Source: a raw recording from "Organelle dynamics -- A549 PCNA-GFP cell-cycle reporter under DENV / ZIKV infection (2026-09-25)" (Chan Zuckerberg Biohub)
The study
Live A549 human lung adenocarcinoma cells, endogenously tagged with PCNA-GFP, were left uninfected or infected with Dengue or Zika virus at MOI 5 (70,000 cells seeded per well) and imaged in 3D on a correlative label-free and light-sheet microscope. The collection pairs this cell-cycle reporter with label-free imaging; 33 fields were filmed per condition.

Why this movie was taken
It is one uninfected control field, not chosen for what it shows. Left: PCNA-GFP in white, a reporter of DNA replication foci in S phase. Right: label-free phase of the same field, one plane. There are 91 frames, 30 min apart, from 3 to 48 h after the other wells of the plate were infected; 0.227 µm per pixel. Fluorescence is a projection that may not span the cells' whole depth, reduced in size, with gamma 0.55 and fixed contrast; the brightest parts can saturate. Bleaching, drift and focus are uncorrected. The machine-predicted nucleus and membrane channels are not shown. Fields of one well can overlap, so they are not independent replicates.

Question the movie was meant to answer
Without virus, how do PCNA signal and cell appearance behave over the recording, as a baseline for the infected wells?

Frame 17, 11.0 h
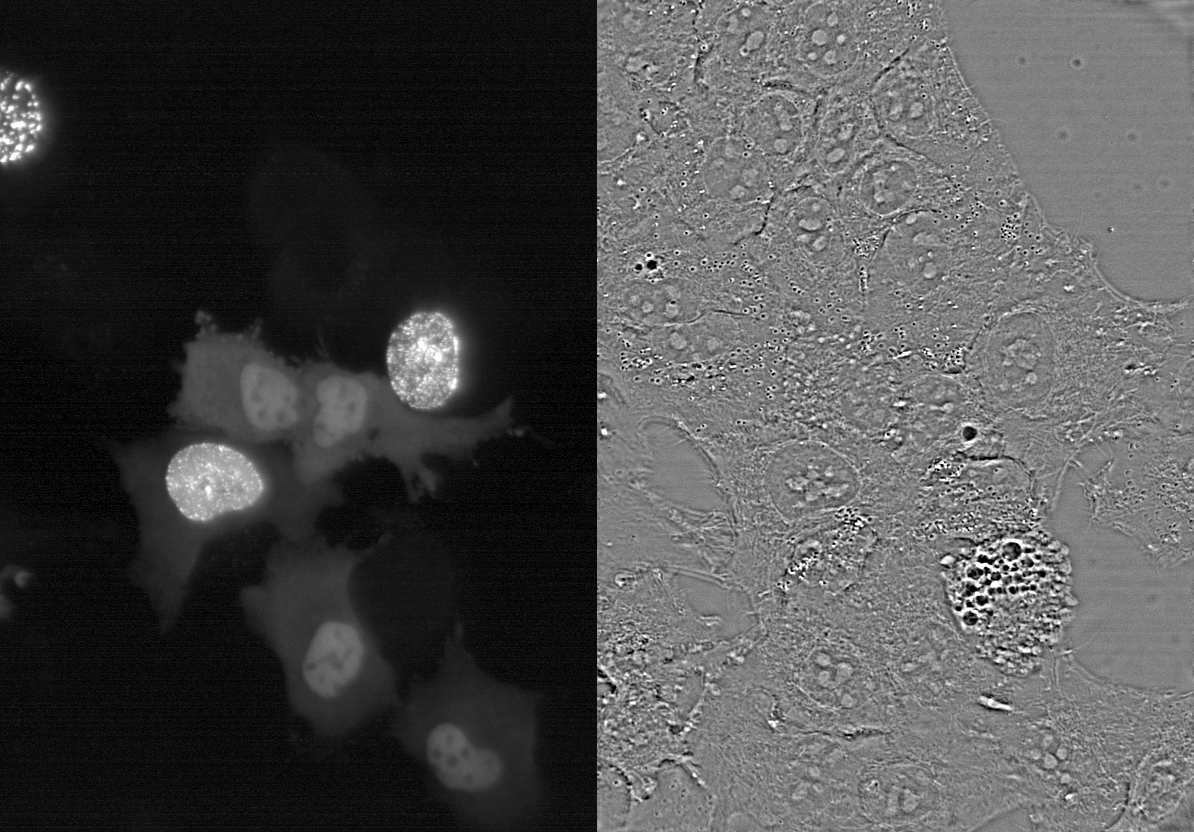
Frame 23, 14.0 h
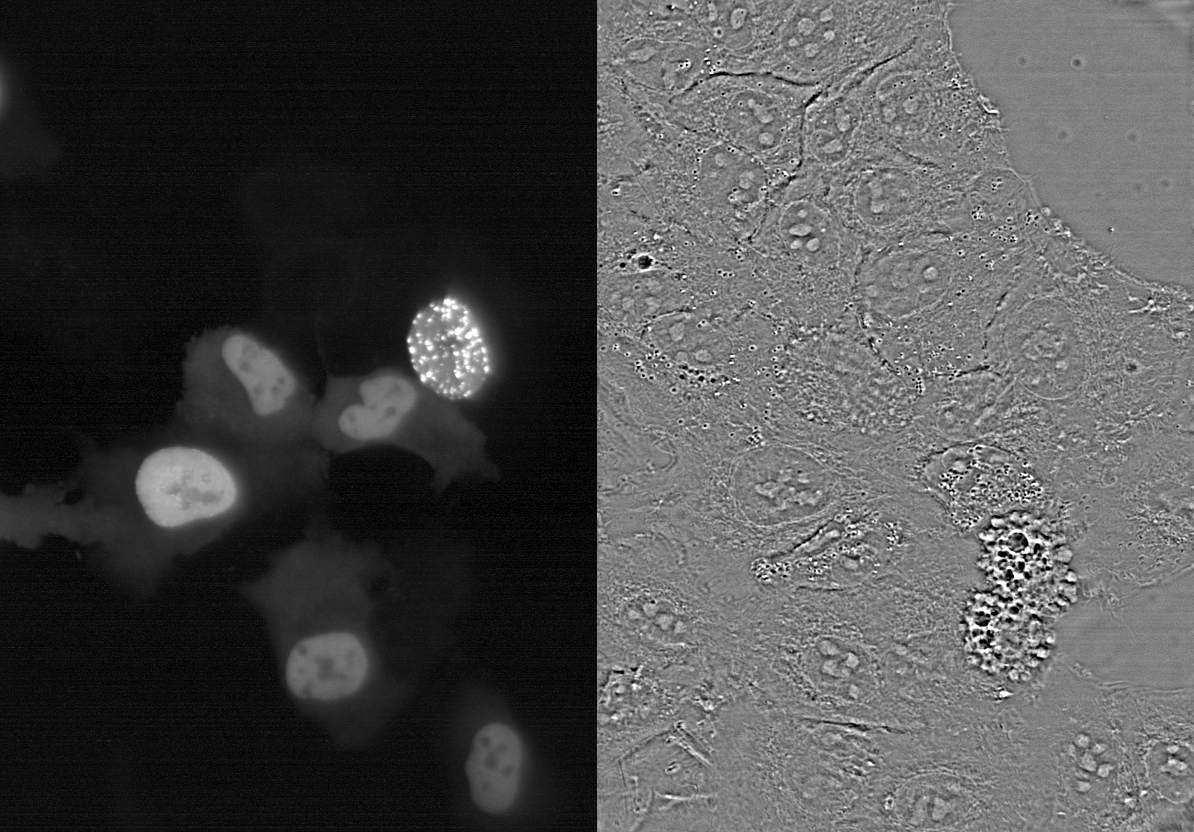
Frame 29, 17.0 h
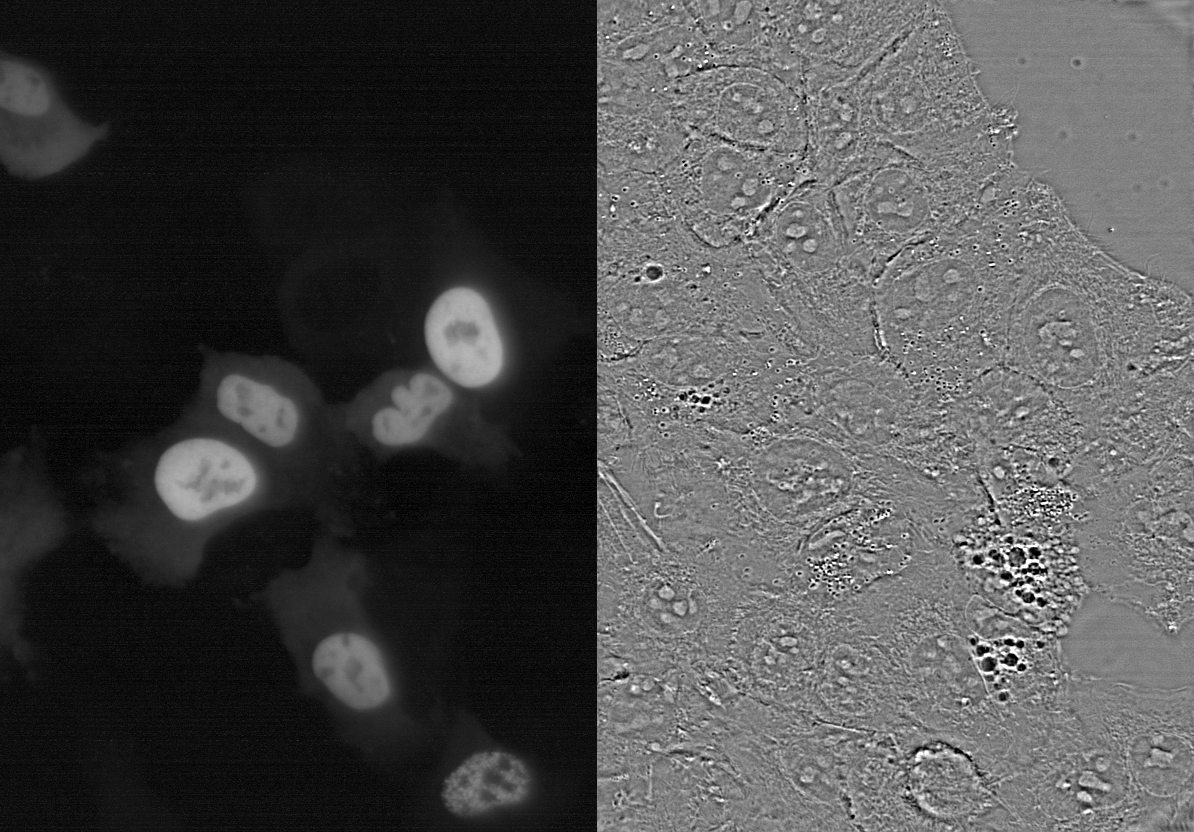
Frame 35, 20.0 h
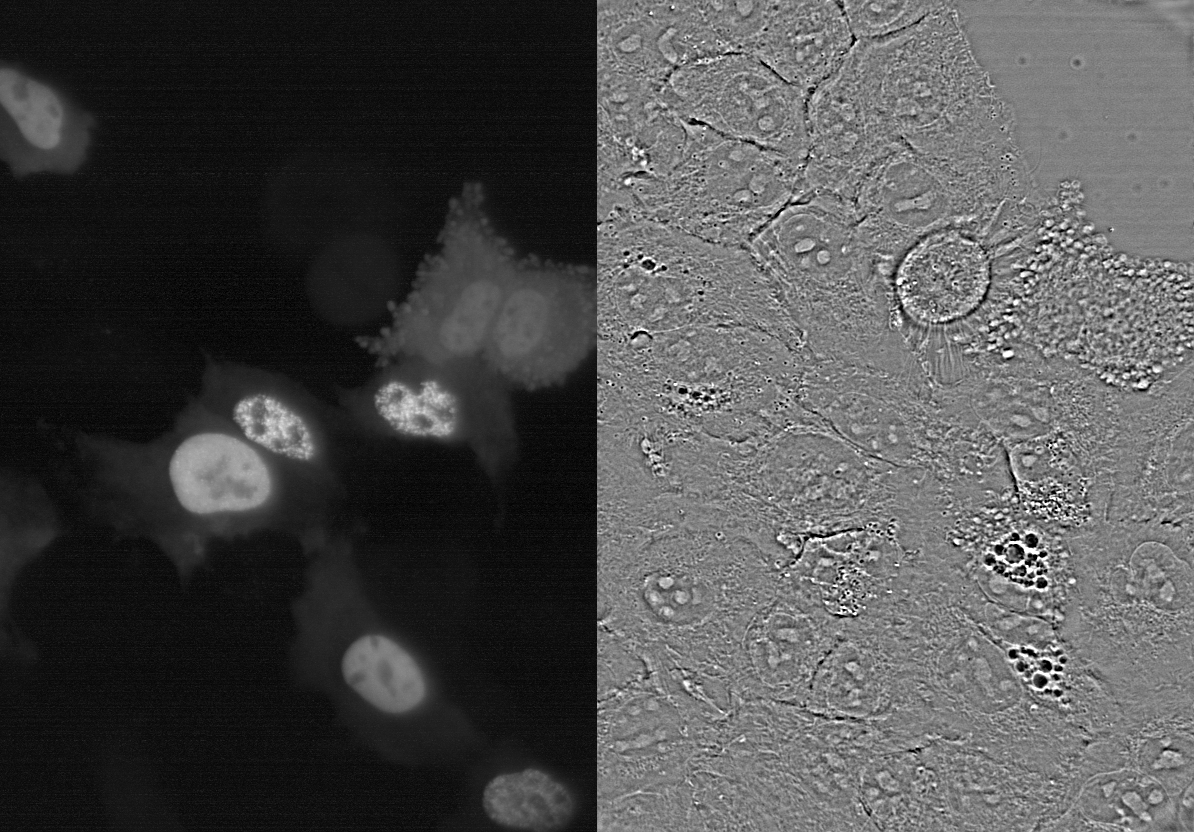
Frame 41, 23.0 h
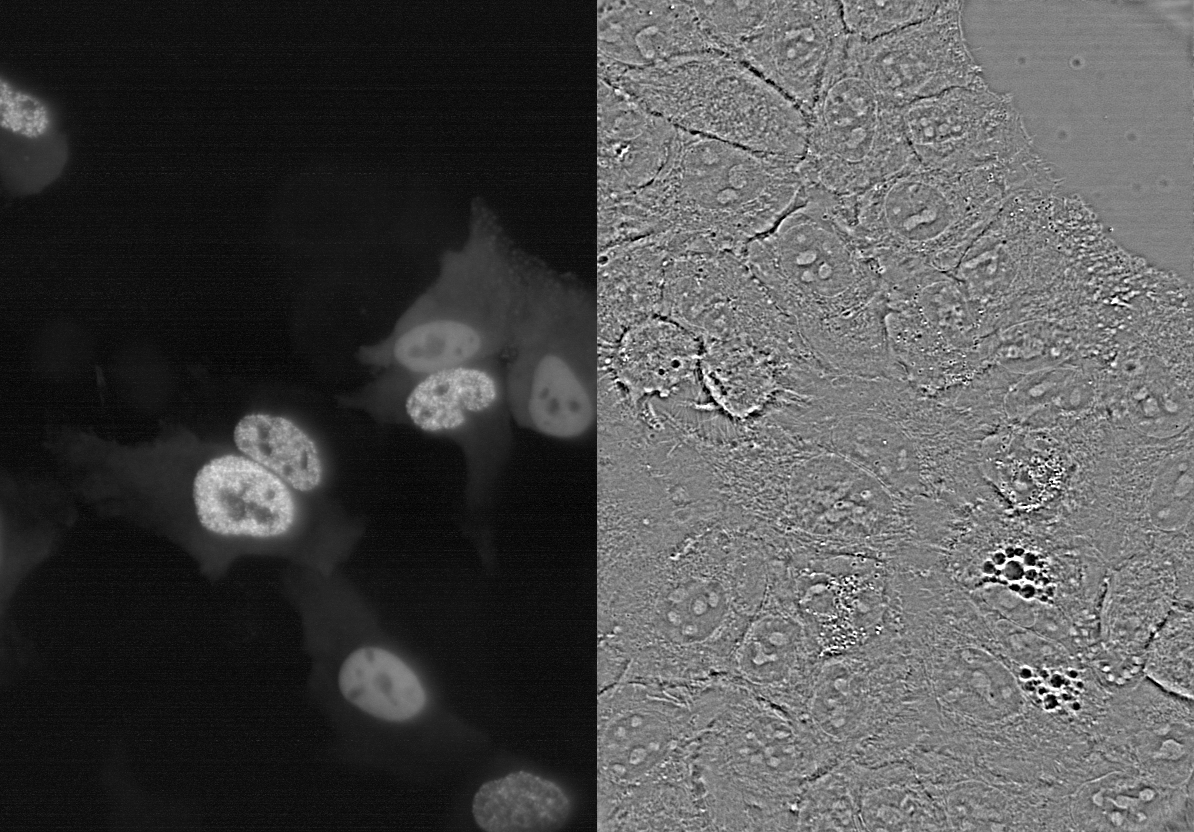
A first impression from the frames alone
Both replication rounds in the large nucleus end without the usual large late-S clusters. Seen: other labelled nuclei pass through a few large, very bright clusters on dim nucleoplasm before becoming smooth. In this nucleus fine foci fade over hours on bright nucleoplasm, both at 12-14 h and at 36-48 h. It gathers brighter internal foci near 33.5 h but returns to a fine pattern. Known: large late-S clusters mark heterochromatin replication, and some endocycling cells in other animals under-replicate heterochromatin. Inference: this cell may skip, curtail or disperse its late programme, and the first abnormal ending may have preceded the missed mitosis.

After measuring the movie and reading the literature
One doubling nucleus faded out of DNA copying
In one cell of an untreated culture, the nucleus copied its DNA twice without dividing, and its replication spots faded over hours instead of gathering into the bright clumps that ended copying in all 18 other endings measured, although in the second round brighter spots formed for a time and then dispersed.

What cannot be tested comes first: no damage, p21, EdU or DNA-content marker and no unprojected stack is available, so why this happened is inference.

A normal A549 nucleus leaves S phase dramatically. PCNA is drawn into intense clusters, then the nucleus turns smooth. In 18 of 18 other scored S ends from six movies, foci peaked at 9-18% of nuclear signal; the main fall took 0.5 h in 16 and 1.0 h in two.

One nucleus in this field differs (1 of 19). In round 1 its late foci reach only 3% and fade over about 11-14 h. It stays smooth about 6.5 h with continuous area and intensity in every frame, hence no division, and then a normal-looking early-S pattern appears at 20.5 h. Around 31.5-34.5 h brighter foci and a central patch reach 5.7%, then disperse, and sparse sharp puncta linger until 47-48 h. If those puncta are S phase, round 2 lasts about 27 h, against 13.5-15 h in three other nuclei. Round 2 was outside the automatic score. Two corrections to the first reader: the nucleus was of ordinary size in round 1, and round 2 has an aborted or dispersed late wave.

Could the display have produced it? In part. Blur or added free PCNA in five normal late nuclei brings them to 2.9-6.6%, overlapping this nucleus. Saturation in f59-62 and stripes after f75 distort round 2. Depletion of the nucleoplasmic pool barely separates it from others, and two clipped edge nuclei had low peaks too. Sharp puncta, a slow fade, normal neighbours in the same frames and recurrence make masking less likely, about 12%. A larger nucleus in another field clustered normally and divided, so size alone is not sufficient.

Nearest opened paper: low-dose hydroxyurea erases the mid/late PCNA pattern and doubles S length, while replication is eventually completed (PMC3447815). Replicative stress can drive mitotic bypass and endoreduplication through p53 (PMC7619399). A spontaneously stressed S followed by bypass fits the form and order in this cell (about 45%). Desynchronised completion, true under-copying as in trophoblast giant cells (abstract), and repair puncta remain open. Weak foci in new tetraploids may add to round 2 but cannot explain round 1.

The record reports no such result. What is left as new is one untreated cell in which a declustered S end came before a skipped mitosis; whether it predicts one is untested. The claim covers this nucleus only.

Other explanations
1. Late replication completed but desynchronised or dispersed (altered timing or heterochromatin), about 20%. For: fine foci, long tail. Against: nothing decisive; no timing data.
2. Late programme curtailed with late DNA under-copied, about 13%. For: no cluster stage in either round; known in trophoblast giant cells (PMC4006706, abstract). Against: puncta persist for hours, partial late wave in round 2; no copy number.
3. Projection or optical masking, about 12%. For: blur or added pool imitates the amplitudes, the projection may omit depth, saturation in f59-62, late stripes. Against: puncta and nuclear rim stay sharp, neighbours are normal in the same frames, slow fade seen twice.
4. The 36-48 h puncta are repair or G2 synthesis, not S phase, about 10%; this would shorten round 2 to about 15 h, close to other nuclei, and remove the long-S support for stress.
Size or polyploidy alone is not sufficient: round 1 was at ordinary size and one larger nucleus (C_2_0295, n=1) clustered normally.

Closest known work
Nearest, opened: PMC3447815 - live endogenous PCNA in HeLa; low-dose hydroxyurea removes mid/late patterns, leaves small random foci and doubles S phase, with eventual completion. Same: weak foci without a late stage, long S. Differs: drug-induced, one S phase, no mitotic bypass, and its normal late S lacks the large clusters seen here. What is left as new: the pattern arising untreated, in a cell that then replicates again without dividing (n=1).
PMC7619399 (opened, passages): cyclin E replicative stress, G2 arrest, mitotic bypass, endoreduplication by FUCCI. Same: order of phases. Differs: induced; no PCNA focus pattern in the passages read.
PMC8986533 (opened, passages): newly tetraploid RPE-1 cells have fewer, smaller PCNA foci, longer early S, under- and over-replicated regions. Same: weak foci after doubling. Differs: here the preceding, ordinary-sized round was already abnormal.
PMC5464964 (opened, passages): PCNA granularity normally peaks at S end - the norm this cell breaks.
Abstract only: PMC9226383 (DNA synthesis persists through G2 under mild stress), PMC12316910 (G2 damage, p21, bypass of mitosis), PMC4006706 (under-represented late DNA in trophoblast giant cells), PMC7588055 (centromere timing shifts in maize endocycles).

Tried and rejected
Low PCNA expression: total signal at the first S end is normal. Size or ploidy as sufficient cause: rejected as above. Saturation: negligible in round 1, not in f59-62. Blur or haze: not rejected for amplitude, only made unlikely by sharp puncta and the slow fade. Two apparent 'two S phase' tracks (main track 1, C_2_0350 track 3) are divisions linked across mother and daughter. C_2_0295 giant as a repeat: rejected, normal clusters f46-47. First reader's 'no late clusters' in round 2 is too strong: partial wave at 31.5-34.5 h. Its 'large nucleus' in round 1 is wrong: ordinary size. Ends touching the edge or of irregular shape were filtered out, so 19 is not every nucleus.

